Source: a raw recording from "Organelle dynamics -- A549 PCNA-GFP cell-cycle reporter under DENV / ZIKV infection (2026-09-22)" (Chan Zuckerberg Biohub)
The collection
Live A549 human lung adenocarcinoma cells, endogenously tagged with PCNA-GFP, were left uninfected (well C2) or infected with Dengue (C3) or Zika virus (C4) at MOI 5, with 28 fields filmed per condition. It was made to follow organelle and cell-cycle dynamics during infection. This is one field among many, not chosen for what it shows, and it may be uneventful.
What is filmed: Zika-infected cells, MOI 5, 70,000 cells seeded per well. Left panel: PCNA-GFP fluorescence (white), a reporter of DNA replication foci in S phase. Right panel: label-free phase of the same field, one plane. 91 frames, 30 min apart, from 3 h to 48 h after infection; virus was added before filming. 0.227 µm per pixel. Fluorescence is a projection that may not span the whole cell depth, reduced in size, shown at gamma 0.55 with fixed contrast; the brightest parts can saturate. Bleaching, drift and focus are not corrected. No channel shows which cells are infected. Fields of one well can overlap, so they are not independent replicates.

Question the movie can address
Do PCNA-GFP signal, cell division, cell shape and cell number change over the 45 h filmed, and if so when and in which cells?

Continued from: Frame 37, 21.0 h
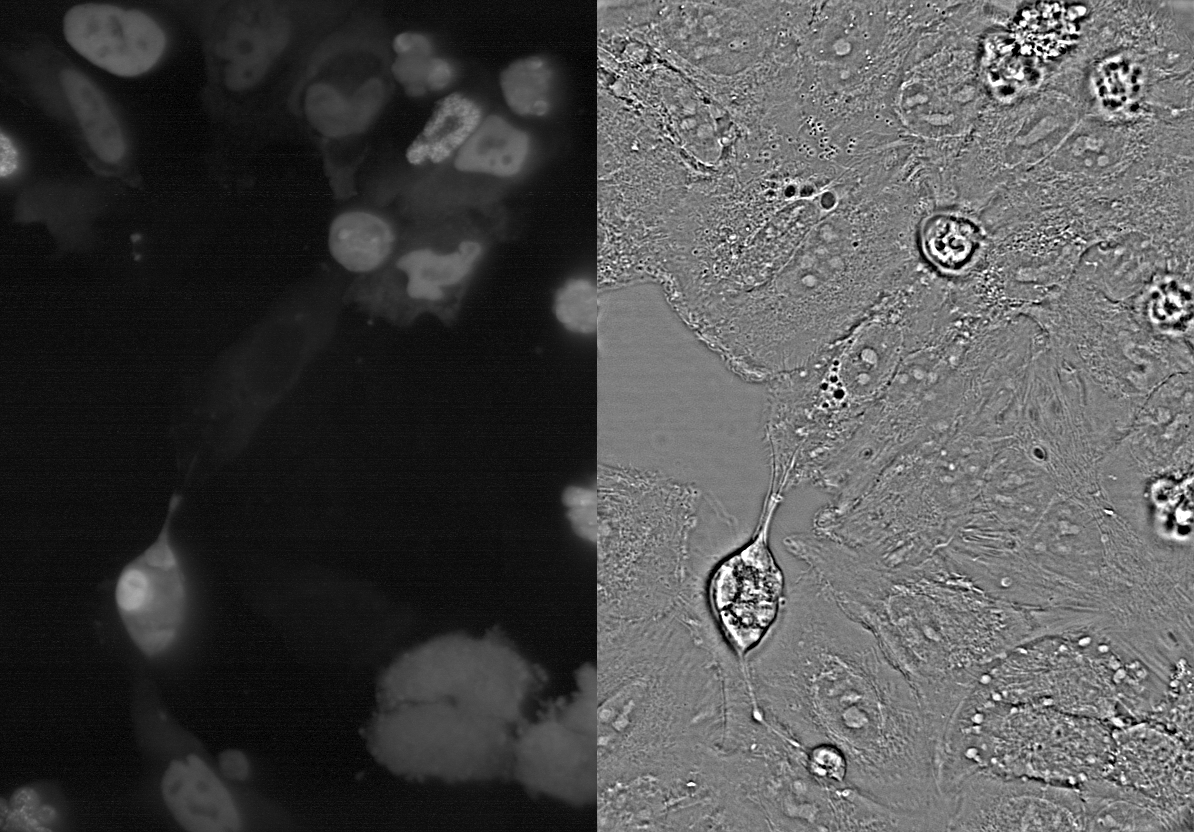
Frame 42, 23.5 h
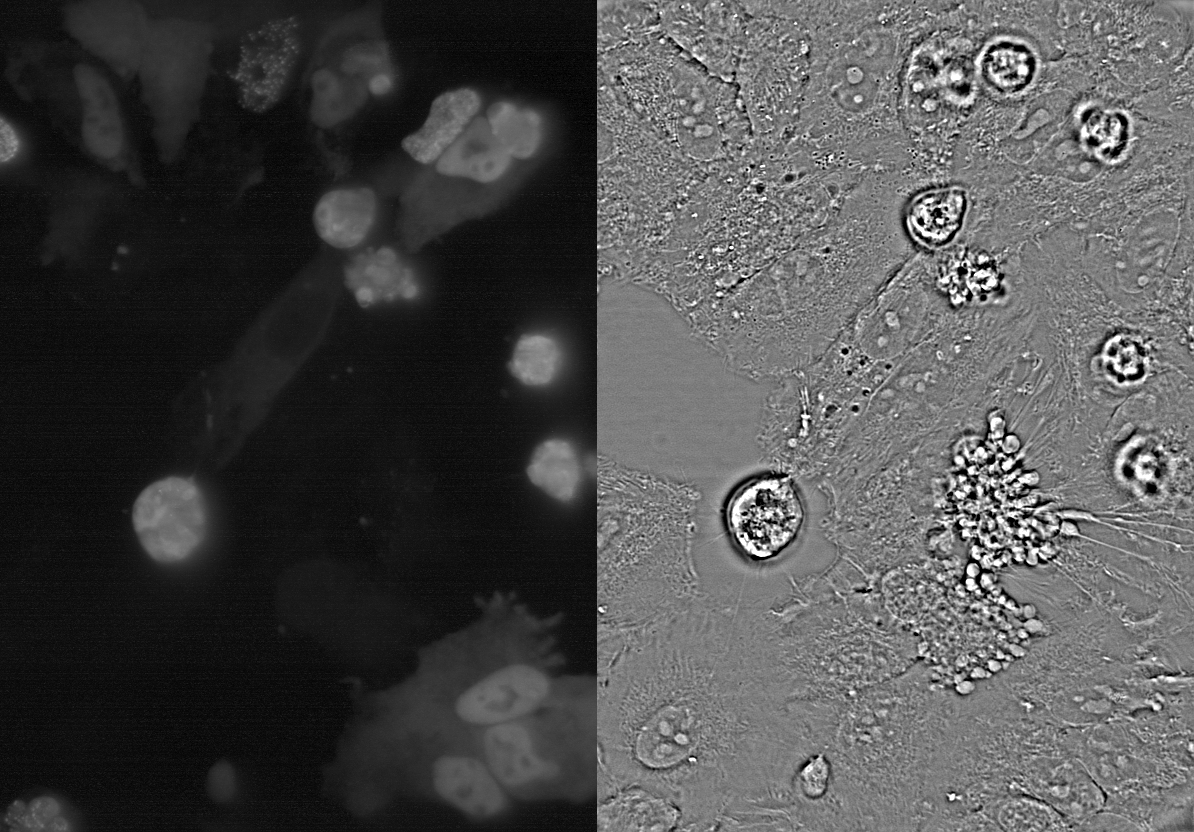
Zika-exposed cells still complete the cycle at 23.5 h while cluster deaths accumulate. The large upper nucleus is intact at 22.5 h; by 23.0 h its cell has rounded with PCNA throughout, and by 23.5 h it is flattening, apparently as two daughters. Its neighbour loads PCNA into many fine foci by 23.5 h, entering S phase. The lower pair's visible daughters concentrate PCNA in three nuclei by 22.0 h, so G1 nuclei reform quickly.

Two cells near the free edge also divide. A faintly tagged one forms a metaphase plate at 22.5 h and two bodies at 23.0 h, and its faint PCNA lies in flattening cytoplasm by 23.5 h. An untagged neighbour has lost its nuclear outline at 22.5 h and is a pair on retraction fibres at 23.0 h, flat by 23.5 h. A third cell beside them, without the even PCNA signal, has contracted on fibres at 23.0 h and blebs violently at 23.5 h, more like apoptosis than a spreading daughter.

A cluster cell with an irregular nucleus, the second of the ruffled pair seen at 3 h, keeps PCNA there until 22.5 h, then breaks into blebs by 23.0 h, as in apoptosis. The spindle cell loses its small PCNA-rich nucleus by 22.5 h and rounds; its nuclear barrier probably fails late in death.

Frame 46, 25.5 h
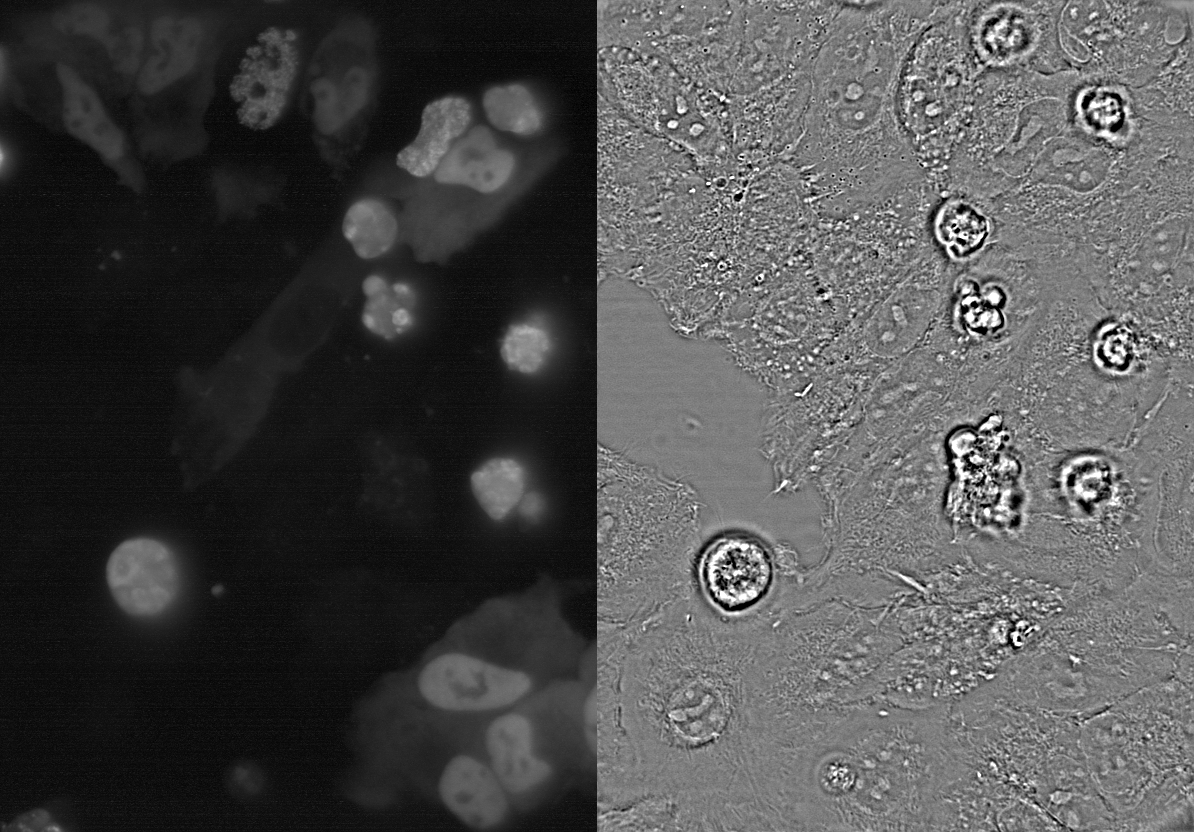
The violent blebbing ends in death, while the cells that had just divided beside it spread. The untagged blebbing cell shrinks into a refractile remnant by 25.5 h, whereas the granular mass holding the faintly tagged daughters flattens by 24.5 h, as cells leaving mitosis do.

Other Zika-exposed cells still divide. A cell with almost no tag rounds on retraction fibres at the free edge at 24.5 h, and by 25.0 h it is flattening, apparently as two daughters. The upper daughters regain faint nuclear PCNA by 25.5 h. The nearby nucleus that entered S phase now has brighter, coarser foci around dark nucleoli, and the lobed cluster nucleus is still replicating after about 6.5 h.

The vacuolated cell has lost nearly all of the large vacuoles it carried at 3 h and remains spread, so they were reversible and not a step towards death.

The former spindle cell remains round with PCNA throughout three hours after losing its nucleus. Having collapsed 3 h after its own mitosis, it is best read as a dead or dying body, not as mitotic arrest. The cell that broke into blebs at 23.0 h condenses into a few large bodies, consistent with apoptosis.

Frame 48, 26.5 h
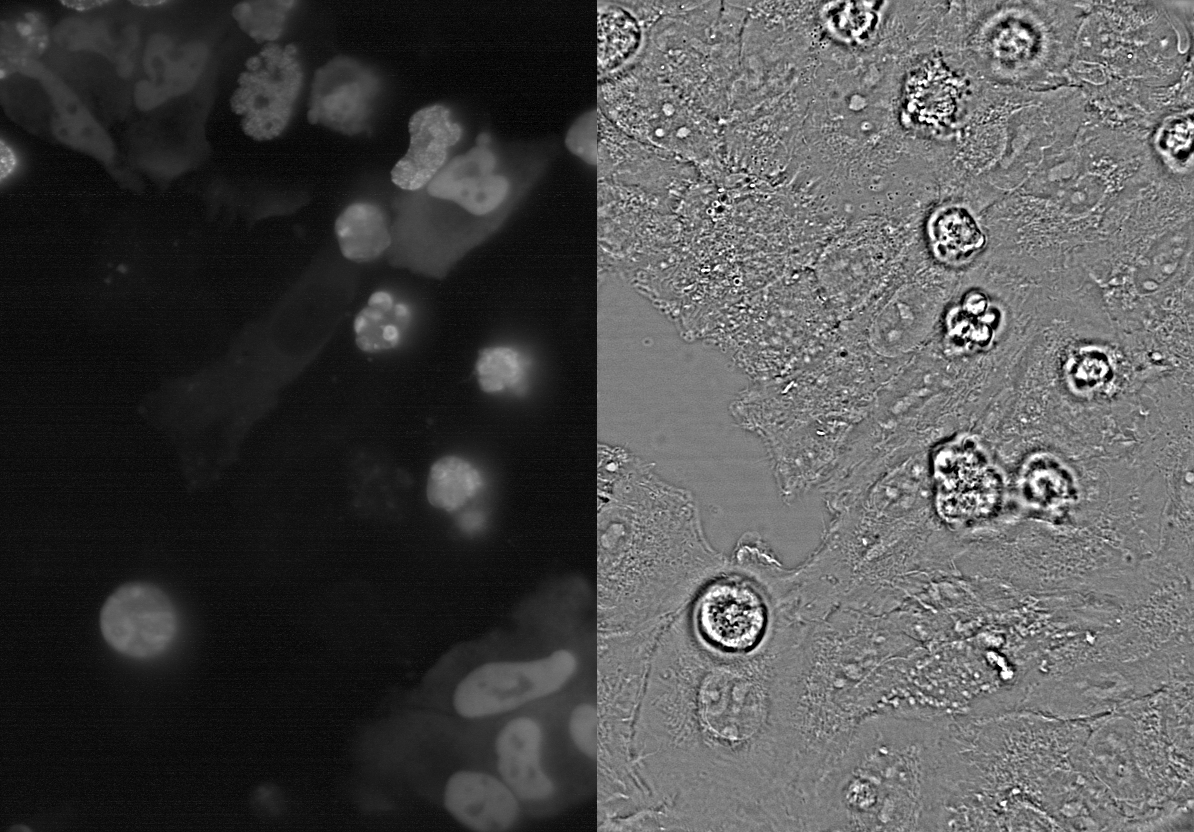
Another tagged cell breaks down while its neighbour is still copying DNA. The cell beside the upper S-phase nucleus still has a PCNA-enriched, indented nucleus at 26.0 h, but by 26.5 h it has pulled in sharply and PCNA is spread through a rough, angular body. It was born in the division completed at 11.5 h and has shown no replication foci since, so mitotic contraction is unlikely and the onset of apoptosis in a long G1 is the better reading. Next to it, clamps remain loaded in coarse foci around dark nucleoli, and the lobed cluster nucleus also still replicates, about 7.5 h after its foci appeared.

The untagged remnant from the 23.5 h blebbing condenses without respreading, confirming that cell's death. The former spindle cell stays round after four hours. PCNA-poor bands now cross it, perhaps clumped chromatin or organelles excluding the protein in a dying cell.

The lower daughters stay spread with diffuse nuclear PCNA, consistent with G1.

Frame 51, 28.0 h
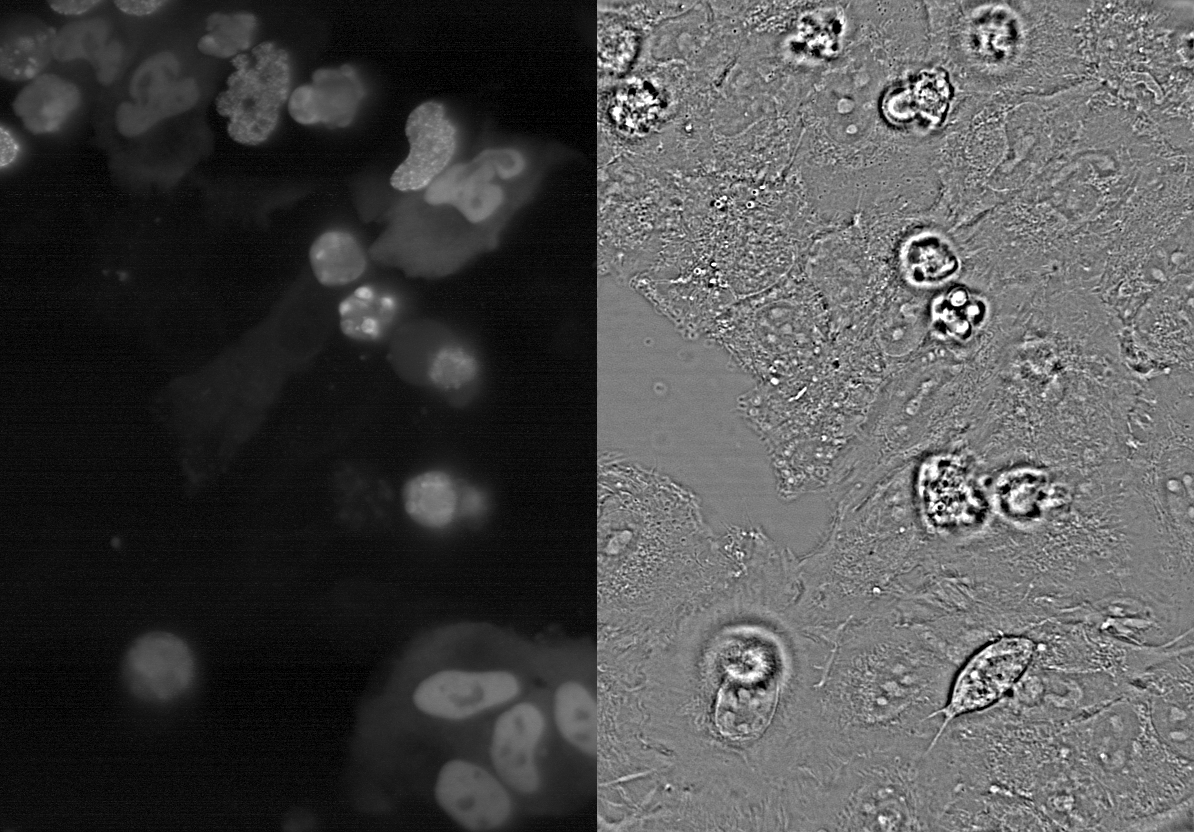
Cell loss widens, and one older apoptotic remnant now fails altogether. Between 27.0 and 27.5 h this cluster remnant puts out a smooth balloon holding dilute PCNA, which swells by 28.0 h as its refractility fades. Its membrane is probably giving way and its contents leaking, as in secondary necrosis of uncleared apoptotic cells.

A spread tagged cell at the upper margin blebs by 27.0 h and is a rounded, granular body with PCNA throughout by 27.5 h, so it is probably dying too. The cell that pulled in at 26.5 h keeps forming large blebs without dividing, which supports apoptosis. In the granular patch left by the divisions at 23 h, an almost untagged cell blebs at 27.0 h, then contracts into a smooth, tethered spindle, much as the free-edge cell did; it may be another recently born daughter, and its fate is open.

That former spindle cell has stayed round for 5.5 h. Its PCNA-poor bands fade, partly perhaps through defocus, and nothing suggests division. The upper and lobed cluster nuclei still hold replication foci, the latter after nine hours.

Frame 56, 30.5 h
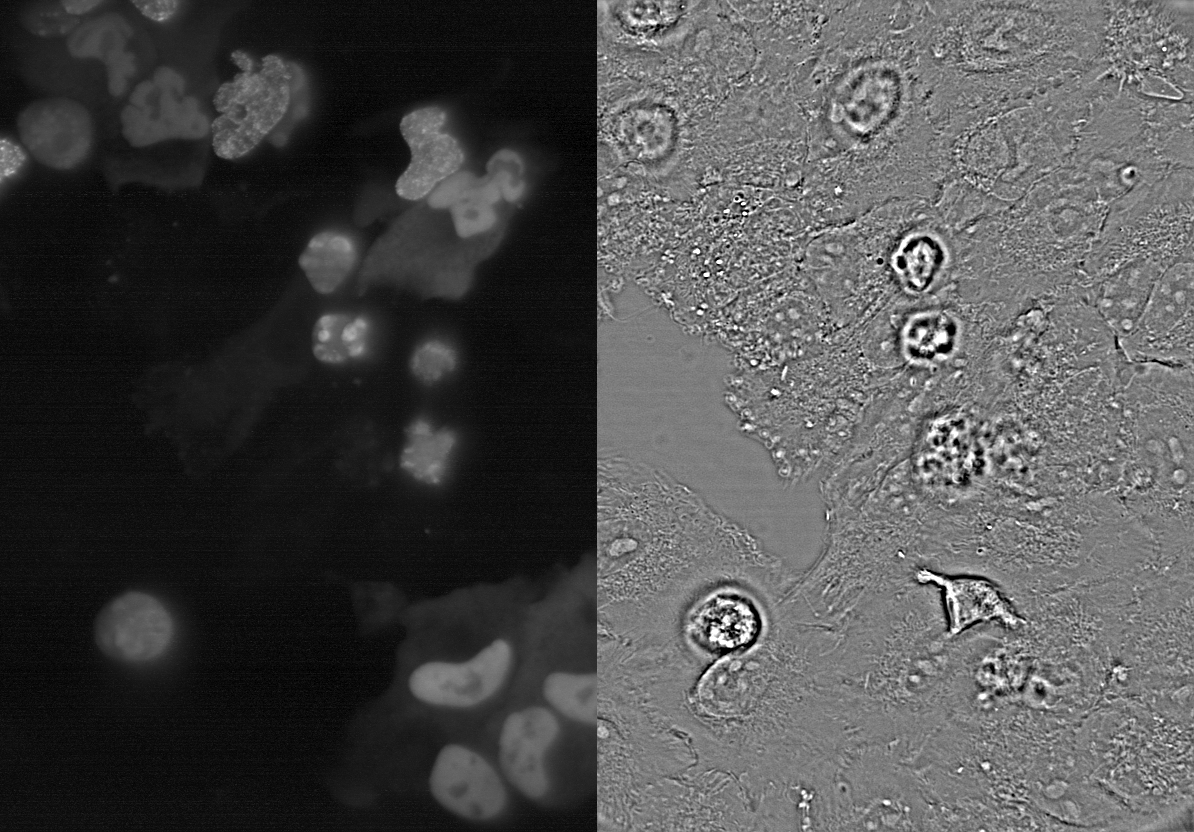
Deaths that began as apoptosis are now ending in membrane rupture. The ballooned cluster remnant loses its dilute PCNA by 29.0 h, leaving a compact granular core. A second remnant balloons at 28.5 h and loses that pool by 29.5 h as its refractility fades. Soluble PCNA probably leaks out while a fraction trapped in condensed chromatin remains, consistent with secondary necrosis.

The untagged spindle becomes a low-contrast granular remnant by 29.0-29.5 h, so it probably lysed. A faintly tagged neighbour then contracts into an angular, tethered body, probably stressed or dying. Beside the upper S-phase nucleus, the formerly blebbing cell swells and smooths, suggesting late death, though respreading is possible.

Both replicating nuclei keep foci, the lobed one after 11.5 h, so its S phase is long or slowed. Several nuclei become more deeply indented, which an expanding Zika ER compartment could cause, but this is unproven. The round former spindle cell retains PCNA, so its membrane is probably intact after eight hours. I see no clear division this interval.

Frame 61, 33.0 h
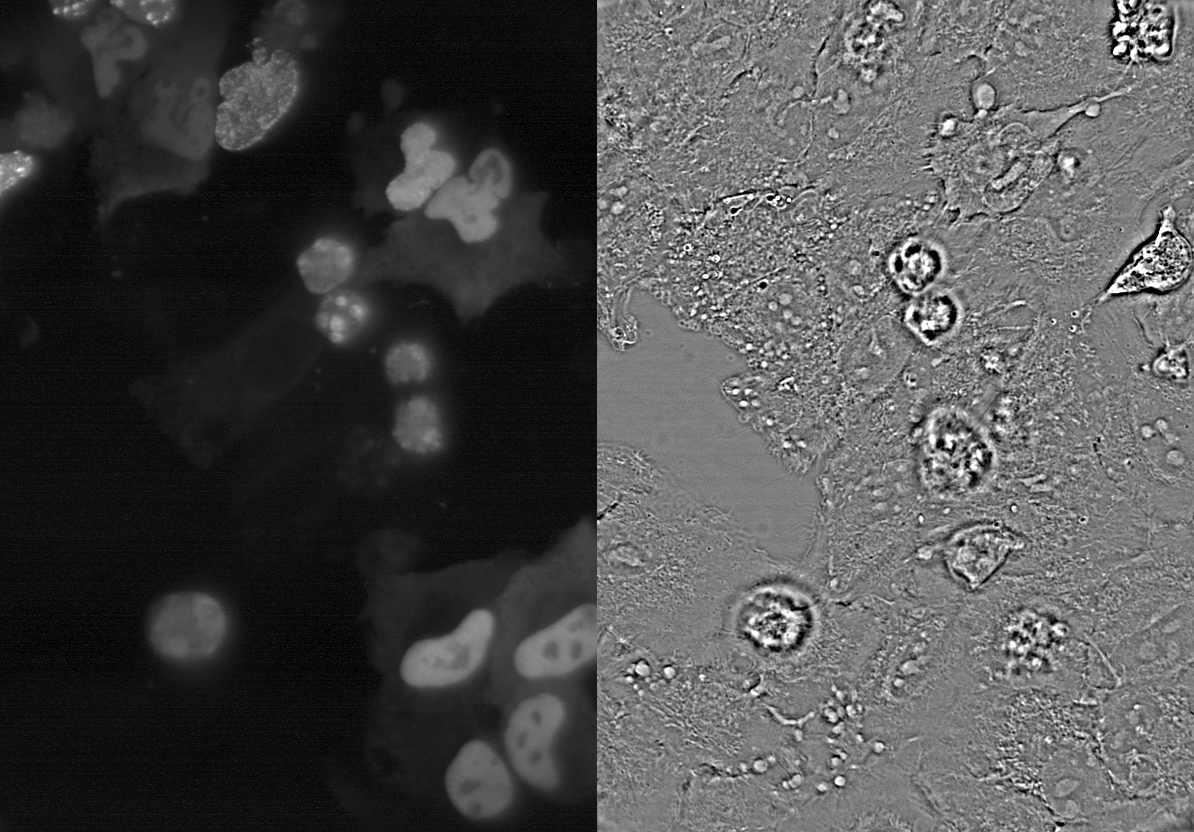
Untagged cells are still dividing at 31-33 h beside cells that die. At the upper margin an untagged cell rounds on a fringe of retraction fibres at 31.0 h, with no nuclear outline, and is two spreading cells at 31.5 h. Below the round former spindle cell, another loses its nuclear outline as it pulls in on radial fibres at 32.5 h, and by 33.0 h its place is taken by spread cytoplasm edged with blebs, the same pattern as daughters respreading at 11.5 h, so it probably divided too.

Deaths continue. At the lateral margin another untagged cell blebs by 31.0-31.5 h, then contracts into a tethered spindle. The two rounded tagged cells near the upper S-phase nucleus become low-contrast granular remnants by 31.5 h and dim, probably leaking PCNA as their membranes fail.

The lobed cluster nucleus loses its foci between 32.5 and 33.0 h, about 13.5 h after gaining them, but its cell retracts and sheds blebs by 33.0 h. Its clamps may have unloaded because replication finished or because it collapsed at the onset of death. The upper S-phase nucleus still carries foci after 9.5 h.

The lower daughters remain diffuse, apparently in G1 about 11 h after reforming nuclei.

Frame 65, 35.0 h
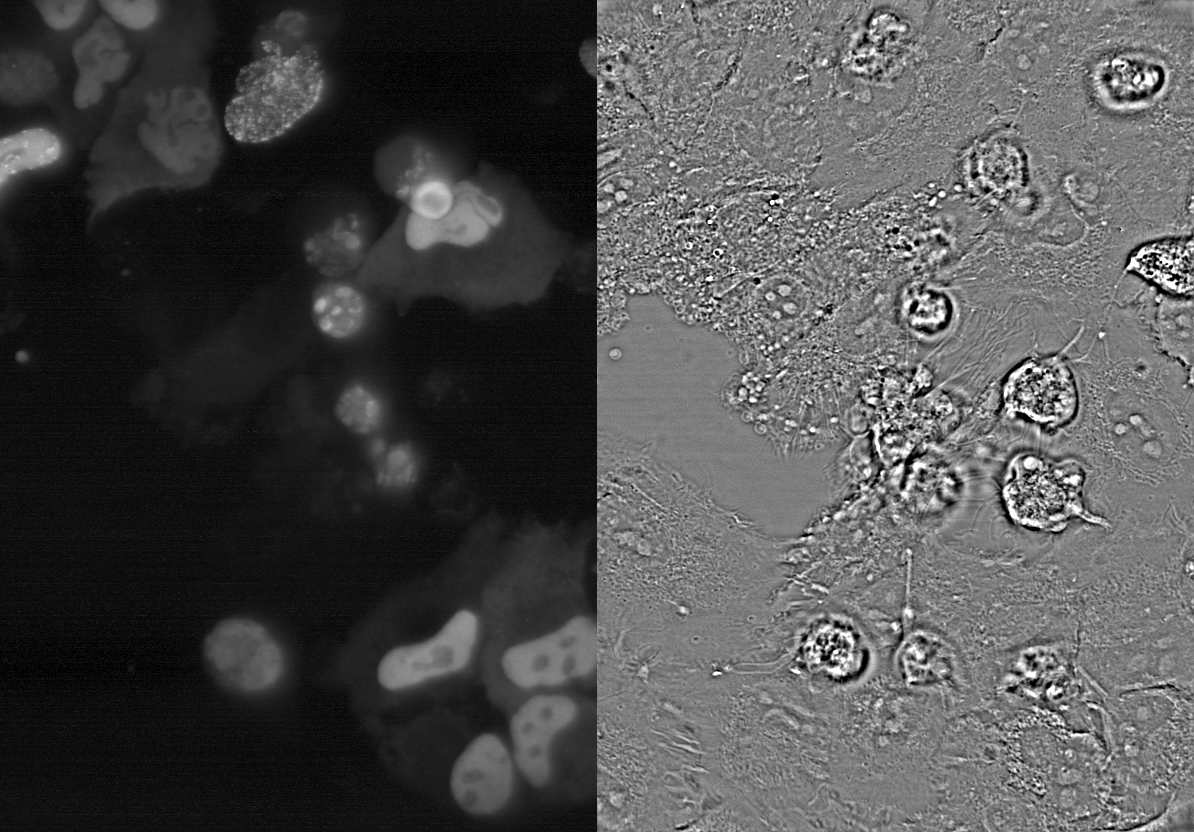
The lobed cluster cell commits to death within 30 minutes. Its nucleus, diffuse at 33.0 h, condenses by 33.5 h into a compact, PCNA-bright ball with small fragments beside it, while the cell body blebs and then rounds. Its loss of foci was therefore probably tied to collapse, though S phase may have ended just before. Its sister from the 7.0 h mitosis keeps an intact, bent nucleus beside it and still has no replication foci.

Two adjoining, almost untagged cells bleb violently at 33.5 h and stand as separate rounded, tethered bodies from 34.0 h without respreading, which favours paired apoptosis over division. One older remnant loses refractility and most of its PCNA by 33.5 h, leaving bound clumps, consistent with lysis.

Surviving cells still finish replication: two upper-margin nuclei lose their foci by about 34.0 h, and one at the lateral margin keeps only a few. The large upper nucleus remains in S phase after 11.5 h. Where the untagged cell contracted at 32.5 h, the blebs have gone by 33.5 h, leaving spread cytoplasm with an intact nucleus, which supports division and not death there.

